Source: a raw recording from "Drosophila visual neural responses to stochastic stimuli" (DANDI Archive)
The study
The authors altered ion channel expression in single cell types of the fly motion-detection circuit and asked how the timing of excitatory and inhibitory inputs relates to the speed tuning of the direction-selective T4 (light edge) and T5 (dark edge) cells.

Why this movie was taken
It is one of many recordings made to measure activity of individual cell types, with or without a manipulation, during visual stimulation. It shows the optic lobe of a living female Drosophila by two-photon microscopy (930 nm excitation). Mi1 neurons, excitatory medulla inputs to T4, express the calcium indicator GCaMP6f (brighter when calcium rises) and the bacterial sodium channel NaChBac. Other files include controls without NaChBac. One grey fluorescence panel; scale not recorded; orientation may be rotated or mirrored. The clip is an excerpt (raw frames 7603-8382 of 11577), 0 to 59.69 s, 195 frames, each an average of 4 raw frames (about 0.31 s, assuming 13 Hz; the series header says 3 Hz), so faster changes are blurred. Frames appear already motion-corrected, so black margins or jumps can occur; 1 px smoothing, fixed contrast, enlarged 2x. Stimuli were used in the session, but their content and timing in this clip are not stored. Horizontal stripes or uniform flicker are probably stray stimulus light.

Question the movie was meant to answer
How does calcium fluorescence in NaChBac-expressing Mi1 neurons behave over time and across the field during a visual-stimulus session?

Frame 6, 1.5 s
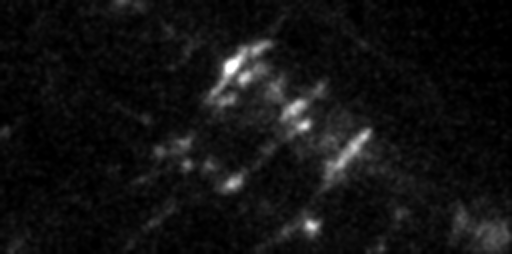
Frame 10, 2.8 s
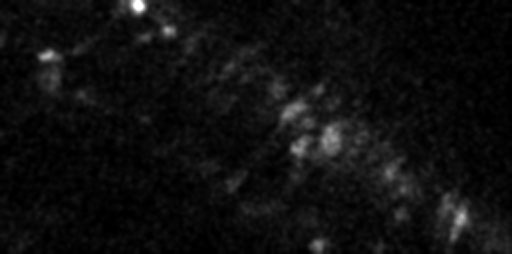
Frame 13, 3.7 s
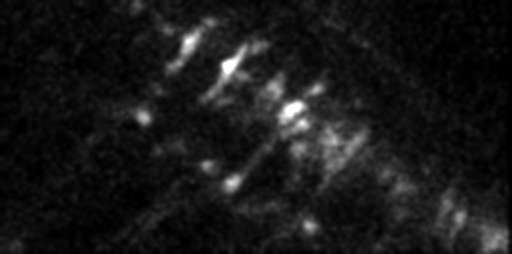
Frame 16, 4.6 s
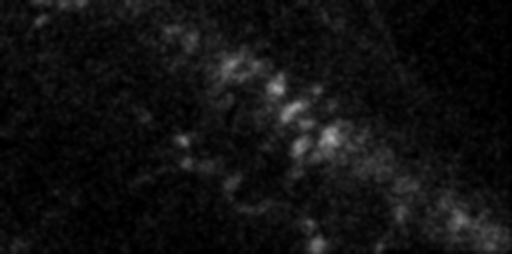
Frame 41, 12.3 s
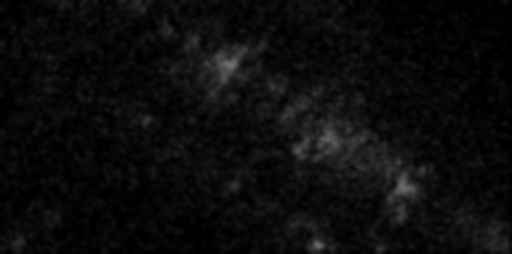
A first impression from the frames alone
Abrupt, stereotyped flares resemble regenerative events more than graded responses. Seen: the crossing profile repeatedly goes from faint to very bright along its whole length within about one averaged frame (30.5, 44.6, 47.7, 56.0 s), and the outermost profile does the same (22.2, 52.6, 56.3 s), followed by decay over about a second. The earlier analysis found seldom a new large rise within 1.2 s and only about 7% variation in detected peaks of the unclipped pair. Known: Mi1 is normally largely graded, and NaChBac can support regenerative depolarization. Inference: all-or-none-like events with a refractory interval are possible. Display clipping, GCaMP saturation, peak-detection thresholds or uniform stimulus steps could imitate them, and the other NaChBac clips lack the pattern.

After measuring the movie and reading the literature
Near-fixed calcium flares in sodium-channel-expressing fly neurons
In one of three flies whose Mi1 visual neurons carry an added bacterial sodium channel, many spots brighten in separate rapid flares with few intermediate sizes, a pattern seen in no spot of five other movies; whether the channel causes it is untested.

First, what speaks against the idea: the pattern occurs in one of three NaChBac flies, and the tests that would establish cause (voltage, graded contrast, a stimulus record) cannot be run from these files.

Mi1 neurons pass light changes to the motion detectors, normally as graded (established knowledge), band-pass signals. In this fly they also carry the bacterial sodium channel NaChBac. Individual profiles sit near baseline, brighten along their length within one or two frames, and fade over about half a second. Adjacent profiles flare separately. Movement is at most 2.2 pixels and background is flat.

The strongest evidence is what is missing: intermediate rises. They make up a fifth or less of rises in 28 of 40 regions here (20 of 31 unclipped ones; 12 of 22 distinct clusters), and in 0 of 40 regions in each of five other movies. Ten clusters here do not meet this mark. Averaging four raw frames does not produce it: three simulated graded responses, averaged alike, keep 40-43% intermediate rises, whereas a threshold process keeps none. Display clipping flatters the uniformity of the bright centres, and the earlier 7% figure reflects a ceiling (r about -0.9 with starting level). Motion correction leaves too little shift to matter. The clip is a one-minute excerpt, so persistence through the session is unknown.

The flares are not strictly fixed in size. Several profiles have continuous sizes, and two never-clipped compartments share their variation (r=0.88).

The refractory claim is weaker. Timing is more regular than shuffles in 15 of 20 clusters here, 10 of 26 and 8 of 27 in the other NaChBac clips, 2 of 12 and 1 of 18 in controls, and 0 of 12 in GluCl-RNAi. That ordering fits the channel. But the shortage of short intervals (37 against 110 expected) is matched in proportion by the GluCl-RNAi movie (9 against 27), so it is no signature of NaChBac, and peaks do not recover with longer waits.

I favour threshold events driven by vision and enabled by NaChBac at about 0.55. Strong transient responses to sparse fixed-contrast stimuli, saturation and a peculiarity of this animal remain. Noise could hide the pattern in clip 195.

NaChBac plateau potentials are known in a fly serotonergic neuron (PMC5030083) and Kenyon cells (PMC12487611), where odour-evoked calcium falls instead. The source paper could not be opened. What may be new is the calcium form of such events in a visual interneuron, in one fly.

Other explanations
1. Graded, strongly transient responses to sparse or strong local stimuli. FOR: ~10 s epochs; stimuli unknown; dataset title says stochastic; different receptive fields could explain weak alignment. AGAINST: three simulated graded responses to random input keep a middle band of 0.40-0.43, though a sparse stimulus of fixed contrast was not simulated and would give uniform flares. About 0.2.
2. Indicator saturation or cooperativity makes sizes uniform. FOR: ceiling in pair and central arbor (r about -0.9); dF/F 97th percentile 4.6-7.2 here (quartiles), against 1.6-4.0 elsewhere. AGAINST as sole cause: a steep Hill curve leaves the middle band of controls at 0.36-0.53 and their interval CV at 0.66-0.76, here 0.16 and 0.44. However, the same curve on NaChBac clip 195 gives 0.27-0.32 with interval CV 0.45-0.48, part of the way. Surely contributes; sole cause about 0.1.
3. State, health, expression level or imaged layer of this one animal, independent of NaChBac. Not testable. About 0.1.
4. Clipping, peak-detector dead time, motion, light flicker. Clipping is real in the bright centres but 20 of 31 unclipped regions show the pattern; the shuffles in a check include the detector's dead time; shift at most 2.2 px. Together about 0.05.

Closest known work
Nearest, opened: PMC5030083 (passages): in the fly serotonergic CSDn, higher Chrimson drive gives a broad NaChBac-mediated plateau potential above subthreshold activity in TTX. Same: threshold-like event from NaChBac. Differs: olfactory-system neuron, optogenetic drive, electrophysiology.
PMC12487611 (opened, checks, passages): NaChBac gives transient depolarisations over 100 ms in 5 of 7 Kenyon cells and 0 of 7 controls, yet odour-evoked GCaMP6f signals shrink. Differs: cell type and direction of the calcium effect, which shows the channel's effect cannot be assumed.
PMC7069908 (opened): normal Mi1 described as band-pass; no NaChBac. PMC13643278 (opened): sodium channels in non-spiking T4/T5; no NaChBac passage returned. PMC13211874 (opened): no match.
Left as new: calcium flares with few intermediate sizes in NaChBac-expressing columnar visual cells in a living fly, in one animal.

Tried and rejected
Rejected as the whole cause: motion and flicker, clipping, detector dead time, saturation. Averaging: graded 13 Hz signals averaged by four keep a middle band of 0.40-0.43.
Results against the reading: jump size in A, streak, tipT, lowT is continuous; no amplitude recovery with interval; short-interval deficit also in GluCl-RNAi (9 against 26.9) and less strongly in all others; GluCl-RNAi median short-interval share is also 0.00, with few events; trace correlation at ~10 s lag is weak, -0.1 to 0.5.
Noise: adding 0.15-0.2 of range to this movie gives 0.37-0.39 middle band and 0.11-0.17 short intervals, near clip 195 (0.40, 0.20), less near clip 870 (0.47, 0.31). Absence in clip 195 is therefore not firm. Control 344 was mostly invalid early; only its last ~37 s was used (98% valid).

